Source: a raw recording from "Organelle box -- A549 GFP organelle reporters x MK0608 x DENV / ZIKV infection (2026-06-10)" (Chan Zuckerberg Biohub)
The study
Live A549 human lung adenocarcinoma cells carrying a GFP organelle marker and an mCherry virus reporter are imaged in 3D with or without dengue or Zika virus, and with MK-0608 (an inhibitor of viral genome replication) or DMSO vehicle.

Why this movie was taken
It is one field of the uninfected, 30 uM MK-0608 condition, a control for the drug without virus. Other movies with this marker show uninfected cells in DMSO and dengue-infected cells with DMSO or MK-0608. Top left: GFP-G3BP1 (stress granule marker), maximum projection that may not span the whole cell depth. Top right: label-free phase, one plane. Bottom left: mCherry pAL40, a dengue infection sensor; from general knowledge, such sensors are anchored in the endoplasmic reticulum and move to the nucleus when cut by the viral protease. Bottom right: merge, GFP green, mCherry magenta. Four frames, 0, 6, 12 and 18 h after the first; 0.352 µm per pixel. Fixed contrast, gamma 0.7; bright parts can saturate. No bleaching, drift or focus correction. Cells can move, divide or detach unseen between frames.

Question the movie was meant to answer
In uninfected cells given MK-0608, how are G3BP1 and the sensor distributed, and does either, or the cell layer, change over 18 h?

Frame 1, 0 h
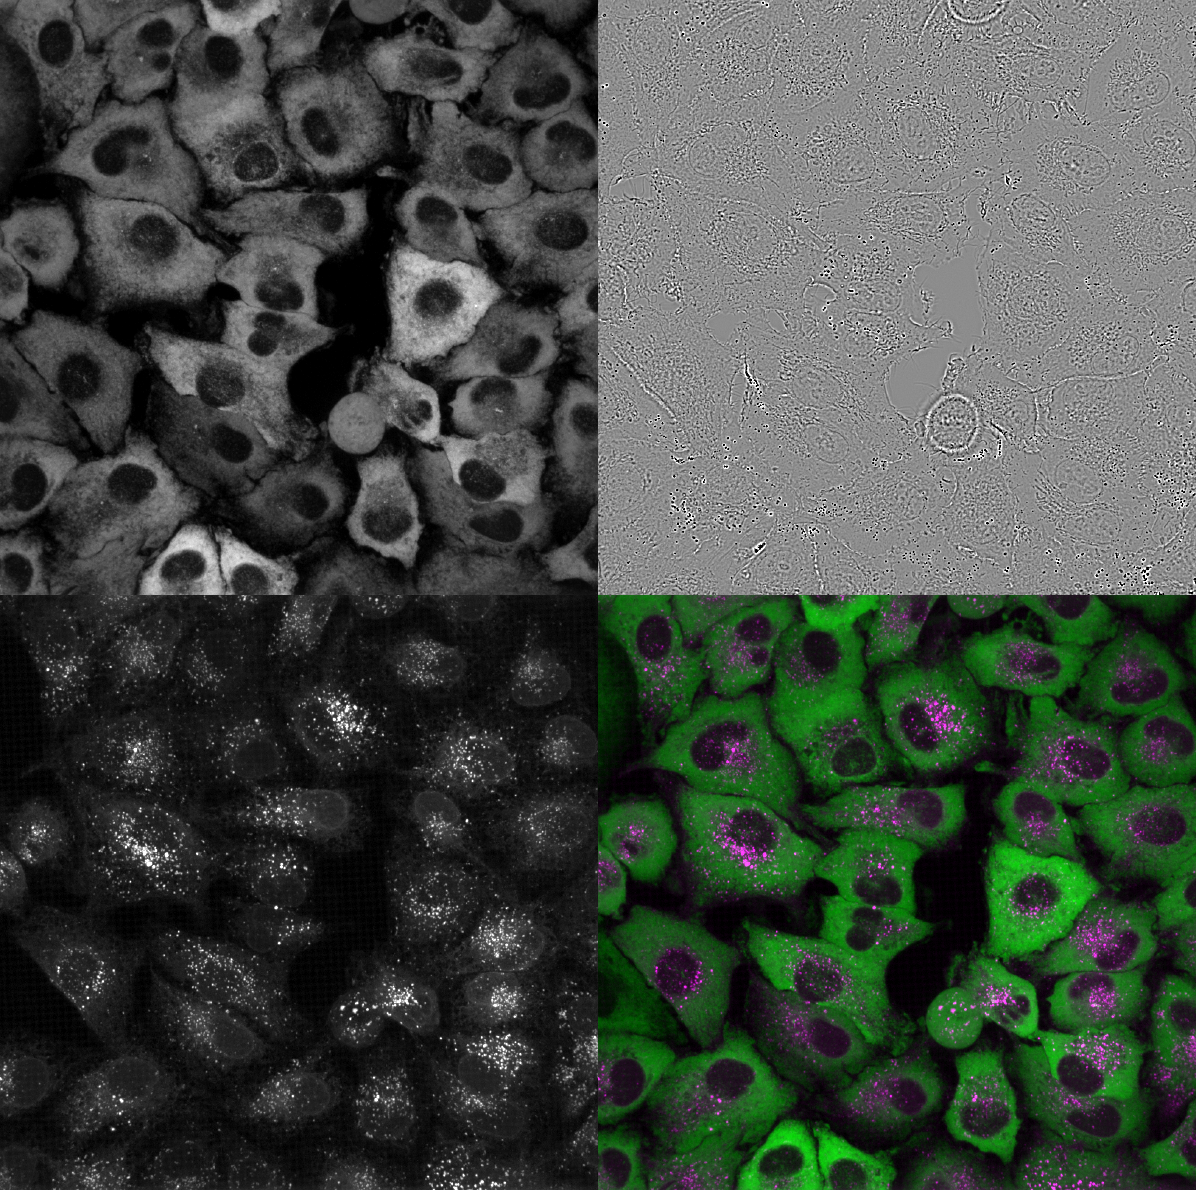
These A549 cells are an epithelial-type lung cancer line, here without virus. G3BP1 is a cytosolic RNA-binding protein that stays dispersed while translation runs normally; when stress stalls initiation and releases mRNA from polysomes, it condenses with that RNA into stress granules. The pAL40 sensor should be held at the ER until dengue protease cuts it, freeing mCherry to enter the nucleus. MK-0608 is a nucleoside analogue aimed at the viral polymerase, so this control asks whether the drug alone stresses cells, shifts the sensor or harms the layer.

At this first time point the cells look unstressed: G3BP1 fills the cytoplasm smoothly and is largely excluded from nuclei, with only a few tiny specks and no clear stress granules. Its level differs between neighbours, probably through uneven transgene expression. The sensor is mostly in bright puncta clustered beside nuclei, over a faint haze and thin nuclear rims that fit some ER-held protein; the puncta may be lysosomes, where mCherry resists degradation, or aggregates. Vehicle-treated cells carry the same puncta, so the drug is not needed to make them. Several nuclei also carry faint, smooth mCherry, so with no viral protease present this is baseline, not infection. The layer is nearly confluent around a central gap, where one rounded cell, about 20 µm across, has G3BP1 throughout and no visible nuclear exclusion, either mitotic or detaching; a second rounded cell is cut by the top edge.

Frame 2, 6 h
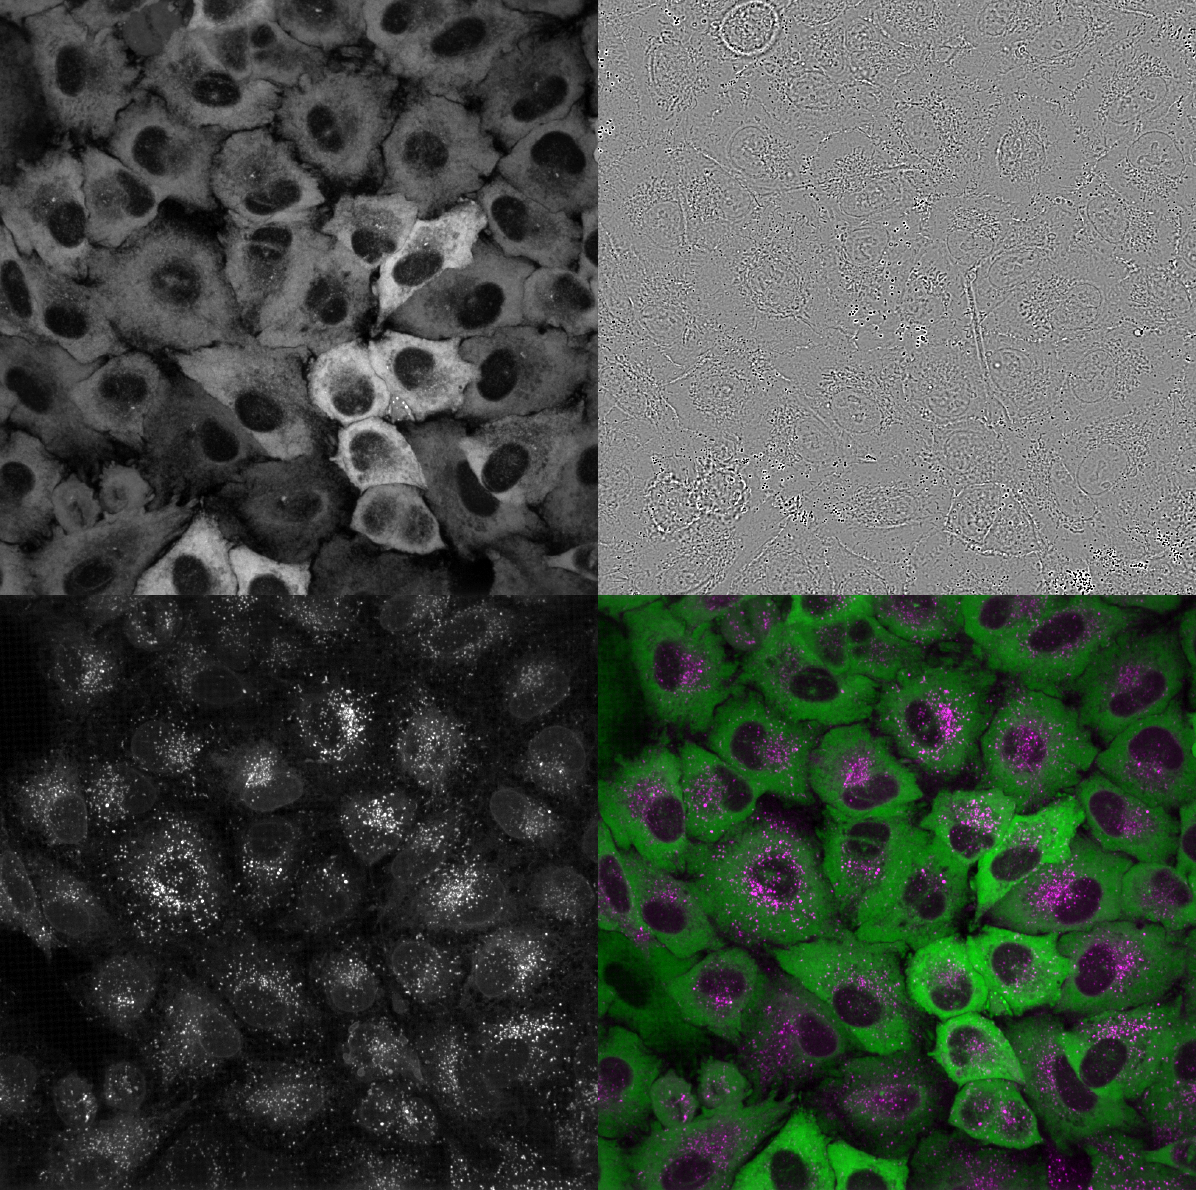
Over these 6 h the layer keeps growing and dividing: cells have spread or moved into the central gap and closed most of it, so the drug is not visibly stopping migration or spreading. The newly rounded cell at the top is almost certainly in mitosis, because a dark band crosses its middle where G3BP1 and the sensor are both kept out, as a chromosome plate seen edge-on would do; sensor puncta lie on both sides of it. Several compact G3BP1-rich cells now sit where the rounded cell and its bright neighbour were; some may be their progeny, but the interval is too long to trace them. Just below them, where a single-nucleus cell bordered the gap, two small nuclei now lie side by side, probably its daughters. Two small, ruffled cells side by side in the lower left, where one large cell was, also look like daughters respreading after division.

G3BP1 remains diffuse and cytoplasmic, so there is still no layer-wide stress response. The few bright specks crowded into a sliver between two bright cells could be local granules or a cell fragment. Its slightly lower level in many cells may be bleaching or focus; vehicle fields lose signal too. The sensor stays punctate beside nuclei, with faint nuclear rims that fit some ER-anchored protein, and shows no general nuclear shift.

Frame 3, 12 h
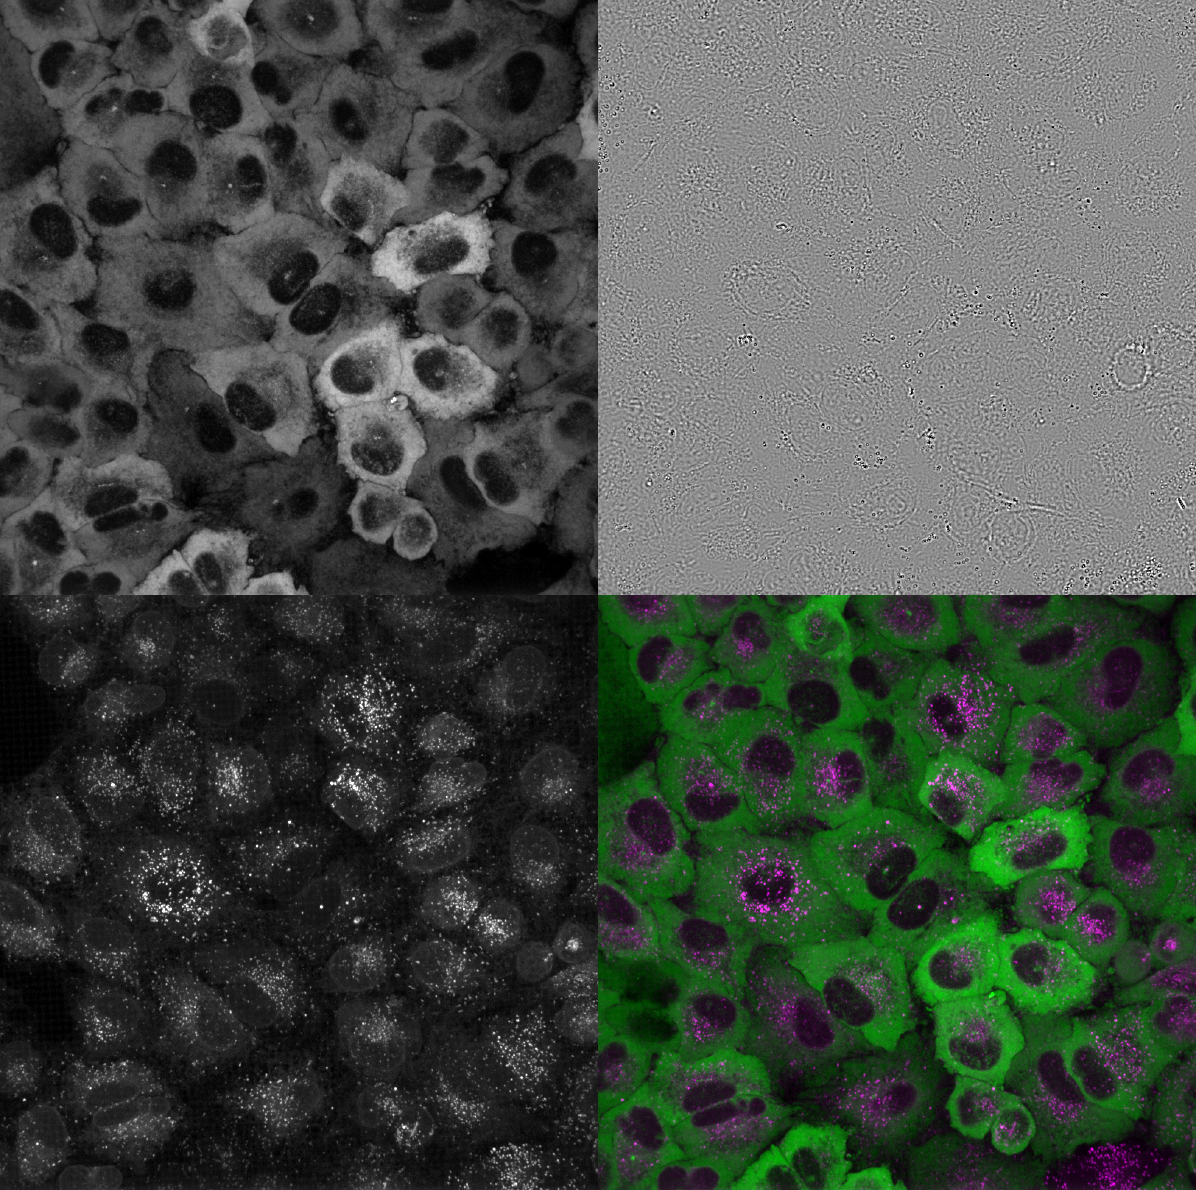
The layer is still proliferating under the drug. Where one large cell on the right carried a dense cluster of sensor puncta, two compact neighbours now each hold their own cluster, as expected if it divided and partitioned its vesicles or aggregates between daughters; a second small pair above probably arose the same way. The mitotic-looking cell at the top has given way to flattened cells, as a completed division would leave. In the lower left, the two small ruffled cells have been replaced at about the same place by two flattened cells with elongated nuclei lying parallel along a shared border, probably the same daughters respread. At the right edge two small rounded cells, about 13 to 15 µm across, now touch. They could be daughters just separated, with nearly all the bright sensor puncta in one of them, although dying cells can also round up. The G3BP1-rich central cells have spread further, but the pair below them remains compact and more sharply divided.

G3BP1 stays diffuse and mostly outside nuclei, so division proceeds without a layer-wide stress response. The speckled sliver is now a small rounded body, making a cell fragment likelier than local stress granules. The sensor remains punctate, with no general nuclear shift. The dark patch at the bottom is not a gap: sensor puncta there mark a cell with little or no GFP-G3BP1.

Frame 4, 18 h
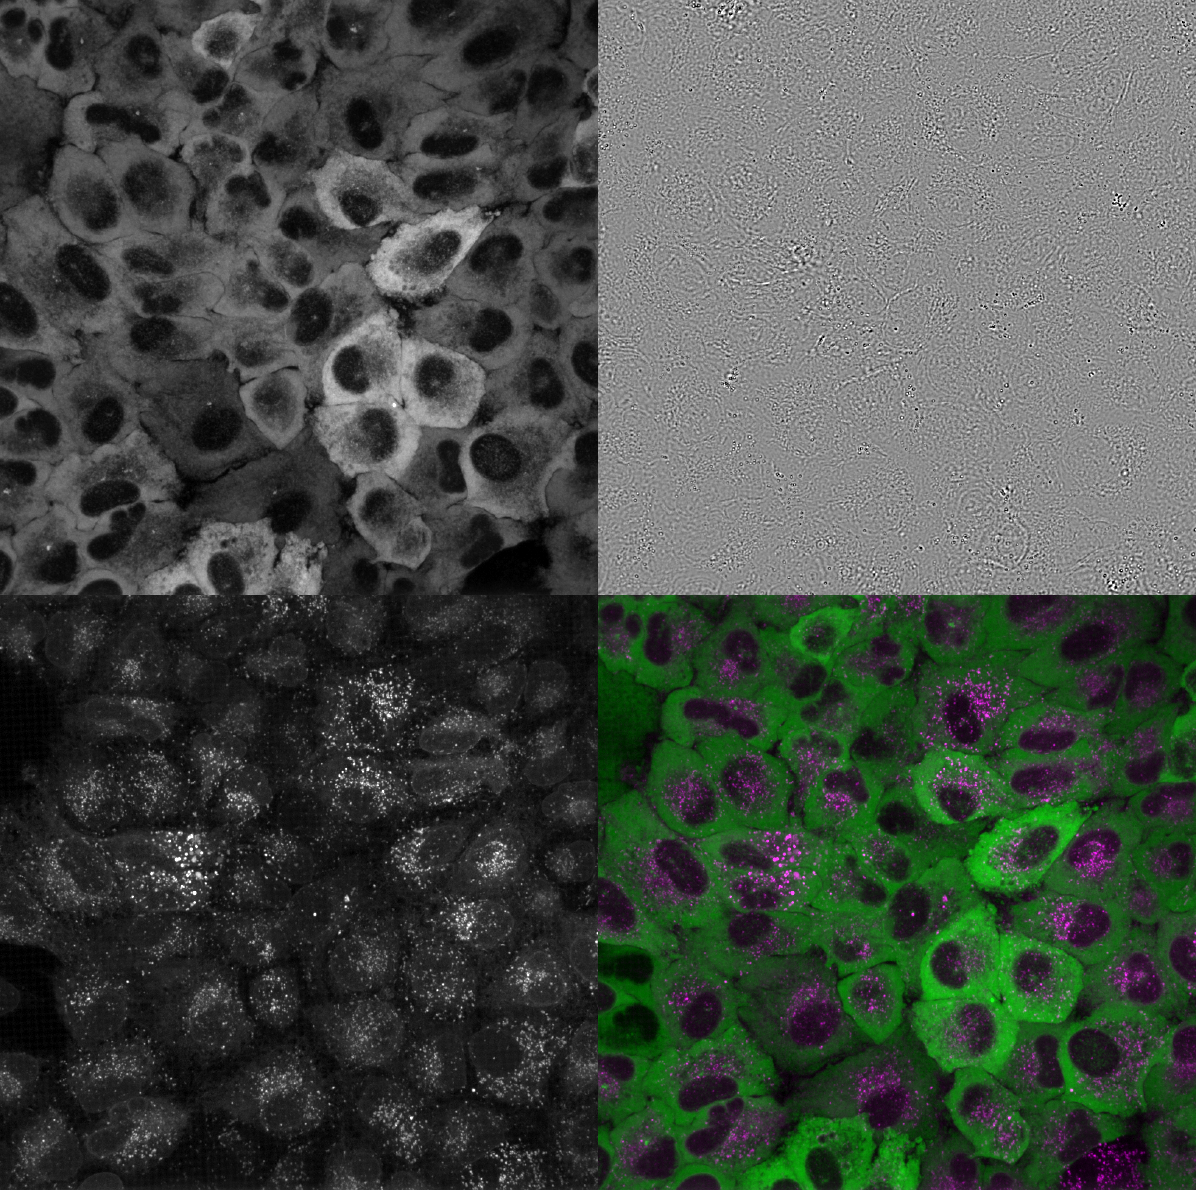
The layer is now packing as it proliferates under MK-0608. The large left-centre cell whose bright sensor puncta ringed one nucleus has been replaced by two smaller nuclei with the puncta crowded along one side of both; a cell border outlined by G3BP1 appears to run between them, so it probably divided. Compact cells replacing other large neighbours suggest further divisions, and the field now holds nearly 70 nuclei against about 55 six hours ago. The compact pair on the right can no longer be picked out: larger, spread cells with sensor clusters occupy that area, which fits respreading, but neighbours have shifted too much to say which cell is which. The two rounded cells at the right edge are gone, through respreading or detachment. The three G3BP1-rich central cells meet along straight borders and have lost most of their ruffled free edge as space ran out. Several nuclei are lobed, but some already were, and vehicle-treated A549 cells show lobed nuclei too, so this is not evidence of a drug effect.

G3BP1 remains diffuse and largely non-nuclear; the speckled body has shrunk to one dot between cells, further favouring debris. Sensor puncta persist without general nuclear entry. Over 18 h, the drug causes no evident sustained granule response or sensor activation, though brief granules between frames could be missed.

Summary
G3BP1 stays dispersed in the cytosol while translation runs normally, and condenses with released mRNA into stress granules when initiation stalls. The sensor should stay at the ER until dengue protease frees its mCherry to enter nuclei.

At 0 h these uninfected cells form a nearly confluent layer around a central gap. G3BP1 is smooth and largely outside nuclei, while the sensor is mainly in juxtanuclear puncta with faint nuclear signal in some cells. By 6 h neighbouring cells have largely filled the gap, a rounded cell at the top shows a band like a metaphase plate, and small cell pairs suggest recent division. By 12 h that cell has given way to flattened ones and more compact pairs have appeared, including two neighbours that each hold a sensor cluster where one large cell had been, and two small rounded cells touching at the right edge. By 18 h the cells are smaller and more tightly packed, with G3BP1-rich cells joined along straight borders. Nuclei in the field rise from about 45 to nearly 70. Both reporters keep their basic distributions throughout, so the layer continues to grow under MK-0608 without visible sustained stress.

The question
G3BP1 remains diffuse, cytoplasmic and largely non-nuclear in all four frames. Its scattered specks never become a layer-wide granule response, and the speckled body between the bright cells (6 to 18 h) is probably debris. The sensor remains punctate beside nuclei, without general nuclear entry: nuclear and perinuclear background stay about equal throughout. Both readouts can respond, because in a dengue-infected vehicle field of the same dataset the sensor fills nuclei (about 15 times the perinuclear background by 18 h) and some cells form bright G3BP1 granules. The layer does change, through gap filling (0 to 6 h), probable divisions (throughout) and packing (12 to 18 h).

Two uninfected DMSO fields look the same: diffuse G3BP1, juxtanuclear puncta and no general nuclear shift. Their G3BP1 level falls by about 12 to 24% over 18 h and their puncta dim by about 14%, against about 10% and 16% here, so these slow losses need no drug effect and may be bleaching or focus. The movie answers clearly for distribution at these times. It cannot exclude slower growth, because the DMSO fields came from one other well and began more crowded, nor transient granules between frames.

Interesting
1. Most bright sensor is punctate rather than reticular, with or without drug. It may be mCherry accumulating in lysosomes after ER turnover, since mCherry keeps its fluorescence there (PMC3931630), or aggregating. The puncta are certain, their identity is not. LysoTracker or LAMP1, an ER marker and bafilomycin would test this.

2. The large left-centre cell at 12 h gives way by 18 h to two nuclei flanked by one group of bright puncta. A G3BP1-outlined border appears to pass between the nuclei, so division is likelier than a binucleate cell after failed cytokinesis. Confidence is moderate, because the mitosis fell between frames. Lobed nuclei also occur in the DMSO fields. A membrane and DNA marker, imaged every few minutes, would decide.

3. GFP-G3BP1 differs strongly between cells, yet even the brightest lack obvious granules. G3BP1 overexpression alone can drive granule assembly in other work (PMC13036192), so levels here are probably below that threshold. In the dengue-infected vehicle field both dim and bright cells carry granules, so low or high expression does not by itself prevent them. Confidence is moderate. An arsenite dose series would show whether expression level shifts the threshold.

